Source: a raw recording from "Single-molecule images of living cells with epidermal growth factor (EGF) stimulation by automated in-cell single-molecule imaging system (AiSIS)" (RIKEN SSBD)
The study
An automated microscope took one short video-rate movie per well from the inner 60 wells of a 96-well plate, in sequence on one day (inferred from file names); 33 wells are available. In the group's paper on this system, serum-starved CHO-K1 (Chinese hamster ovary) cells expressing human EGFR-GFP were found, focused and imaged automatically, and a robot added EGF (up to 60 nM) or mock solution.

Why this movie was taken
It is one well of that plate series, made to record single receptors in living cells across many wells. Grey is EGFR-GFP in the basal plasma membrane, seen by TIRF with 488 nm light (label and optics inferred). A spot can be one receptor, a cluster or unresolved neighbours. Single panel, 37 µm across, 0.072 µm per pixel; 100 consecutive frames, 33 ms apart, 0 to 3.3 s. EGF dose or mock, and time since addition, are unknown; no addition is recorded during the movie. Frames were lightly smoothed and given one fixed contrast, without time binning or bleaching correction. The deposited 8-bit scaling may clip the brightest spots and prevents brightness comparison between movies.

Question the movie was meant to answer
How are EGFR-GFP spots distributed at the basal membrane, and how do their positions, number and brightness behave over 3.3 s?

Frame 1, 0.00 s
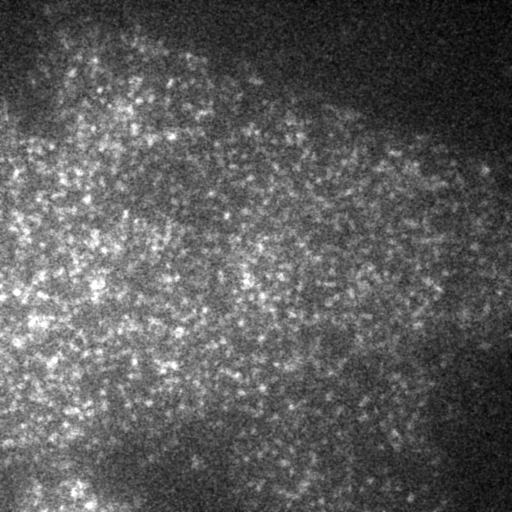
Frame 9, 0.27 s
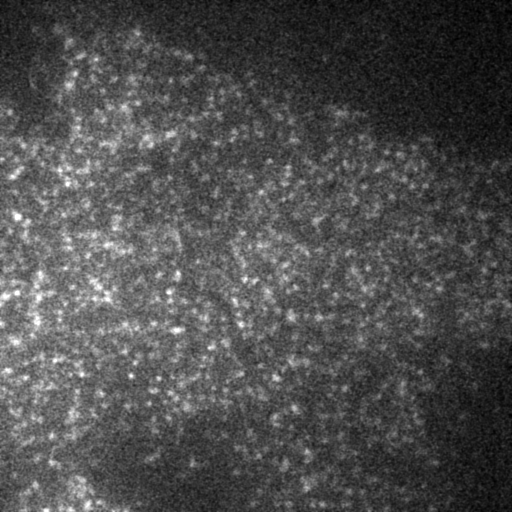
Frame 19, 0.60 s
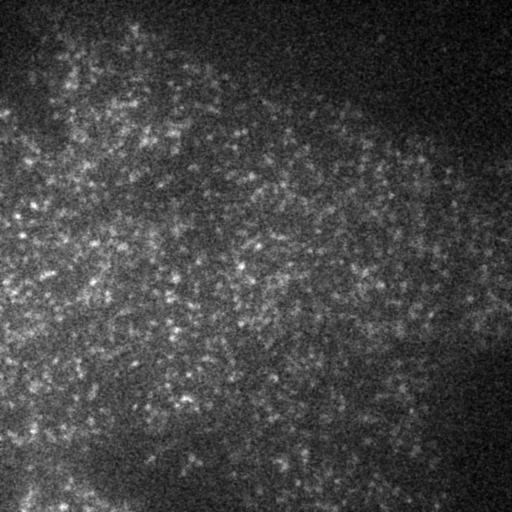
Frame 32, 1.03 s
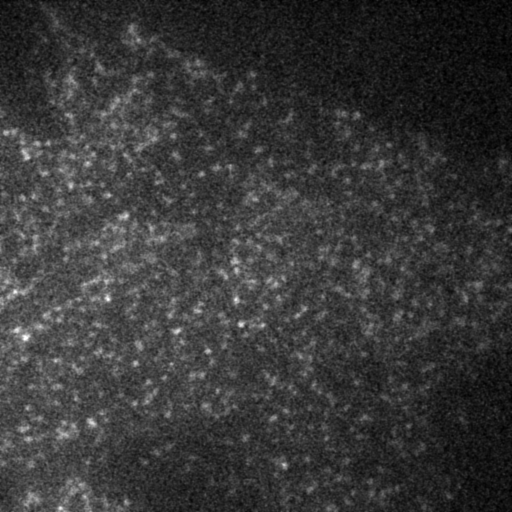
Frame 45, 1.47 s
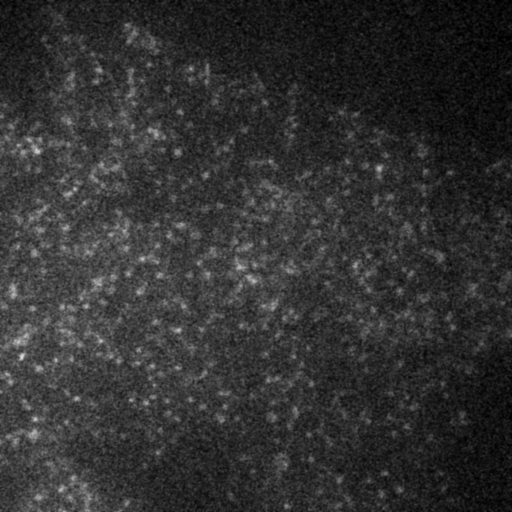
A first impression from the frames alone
A population of fixed sites outlasts the typical bleaching time of the signal. Seen and measured in the notes: about 60 positions are occupied for more than 60% of the movie, against none or one by chance, while the corrected signal halves by about 1.5 s. Inference: sites that stay lit this long either hold several GFPs or are refilled by mobile receptors, so the membrane has a lasting spatial pattern beneath rapid turnover. Coated pits, adhesions, actin corrals and docked endosomes are all candidates. The spacing and clustering of these sites have not been examined.

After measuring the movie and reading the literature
Long-lit spots look like stopped receptors
In one filmed cell, 25 receptor spots stayed in place for most of 3.3 seconds, and they look mainly like one or two stopped receptors at random places, although many brighten again during the film, so some may receive new receptors.

In living cells many EGFR molecules diffuse while others stop. Are positions that stay lit through this movie special places, or receptors that stopped?

The positions are real. In this one cell, 25 are lit in at least 60 of 100 frames within 0.14 µm; none appear when frames are shifted independently. They look like ordinary spots with about 26 nm jitter. The reader's 'about 60' ranges from 12 to 121 with settings, and the sites are not mainly at the left.

First, what went against the simple account. A fixed particle that only bleaches should rarely brighten, yet 17 of 25 long-lit sites have an upward step, against 13 of 58 injected constant and 2 of 17 injected bleaching emitters. Vacated places also stay more occupied than random positions, 0.17-0.19 against 0.05, more than a second later. So some return or refilling is supported.

Other measurements limit it. 23 of 25 sites sit at or below 1.5 times the typical final drop, so few look like large clusters, although the drop is not a calibrated GFP. Sites are spaced as random points would be; no lattice is visible. As a group, stationary spots lose about half their excess in 10-20 frames. Injected constant emitters stay flat under the same selection and bulk-rate bleachers fade more slowly. Most stationary spots therefore leave or go dark well before bulk-rate bleaching would remove them; the 25 are the tail. A bulk half-time of 1.58 s leaves about four in ten immobile GFPs lit after 2 s, if bulk decay reflects bleaching (inference).

The direct reuse test is small. After a clear loss a new dwell began in the same place in 18 of 470 cases, about 7 expected. Return was commoner after longer stops. Three of 18 returned within 22 nm, as a blinking GFP would; the rest at 40-98 nm, some within measurement error. A new receptor in a small trap and the same receptor wandering back cannot be told apart.

Nearest known work, Ibach and colleagues, found immobile EGFR lasting about one second and aggregating in clathrin-coated pits. The source group reports an immobile EGFR-GFP state with or without EGF and mean oligomer sizes of 1.5 to 2.1. This result fits both. Seen: positions, levels, steps and returns. Untested: what stops the receptors, EGF dependence, and repetition in any other cell. A site lit longer than the bulk half-time does not by itself show several GFPs or refilling.

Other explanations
1. Refilling by different receptors (trap reuse); contributes at some sites, about 50% likely. FOR: upward steps above. After a clear loss of at least 5 frames, a new stationary dwell began within 0.14 µm in 18 of 470 cases (16 of 425 places), against 1.3-1.6% at ring controls, about 7 expected (p 0.0009 for events, 0.002 for places against the highest ring). Return also rises with earlier dwell: 1.4% after 1-2 lit frames, 2.8% after 3-5, 6.2% after 6-7, 4.5% after 8-10 (9 of 198). AGAINST: most vacated places were not reused in the movie (452 of 470).

2. Blinking, or the same receptor wandering back. FOR: 3 of 18 returns lie within 22 nm. AGAINST blinking for the rest: 15 lie at 40-98 nm, versus a split-half error of median 19 and 90th percentile 64 nm, so several overlap the error. Same-receptor return is not excluded and fits the dwell-length trend as well as trapping does. It could account for the whole excess.

3. Fixed multi-GFP clusters; about 15% as main account. FOR: a few traces step down from 2-3 units. AGAINST: 23 of 25 levels.

4. Camera pattern or dirt: below 5%. Receptors stuck to glass under the cell are not excluded.

5. Chance overlap of mobile receptors: below 2% for the 60-frame sites; zero in per-frame and 10-frame-block nulls.

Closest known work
Nearest: PMC4648588 (opened, passages and results). SNAP-EGFR alternates between free, confined and immobile states; the immobile state lasts about one second and tends to aggregate in clathrin-coated pits. Same: stops on the seconds scale. Differs: Cy3 label, clathrin marker, EGF time course. Left as new: only the count, random spacing and reuse rate of sites in one cell.

PMC6076334 (opened, passages): same lab, cell and label; immobile state and oligomer size, no fixed-site map in passages read.

PMC10170156 (opened, passages): EGFR confinement by clathrin and tetraspanin nanodomains, tested directly.

PMC11548882 (opened, passages): same group; EGFR-GFP immobile fraction in HeLa; 55% monomers in the immobile fraction of resting CHO-K1.

PMC6650801 (not opened, abstract): EGFR-eGFP stalling in CHO by FCS and FRAP.

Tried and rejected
- Track-shift null: rejected as evidence for reuse, because it loses about four in five truly continuous injected spots.
- My earlier idea that upward steps are just passing neighbours: tested and not supported.
- Decoy control at other dwell centres gave 48%; circular, discarded.
- Replaced it with return after brief visits; this shows a dwell-length trend.
- Detection check: constant emitters of peak 35 are found in 43% of early and 77% of late frames, peak 20 mostly missed; early occupancy and dim sites are undercounted.
- Raw data effects: no averaging or binning in the movie, and drift is small. 8-bit clipping affects 0.16% of pixels in frame 1 and almost none later, so early bright levels may be underestimated. Smoothing widens spots but cannot create 60-frame persistence. The 2 px occupancy radius and thresholds do set the count.

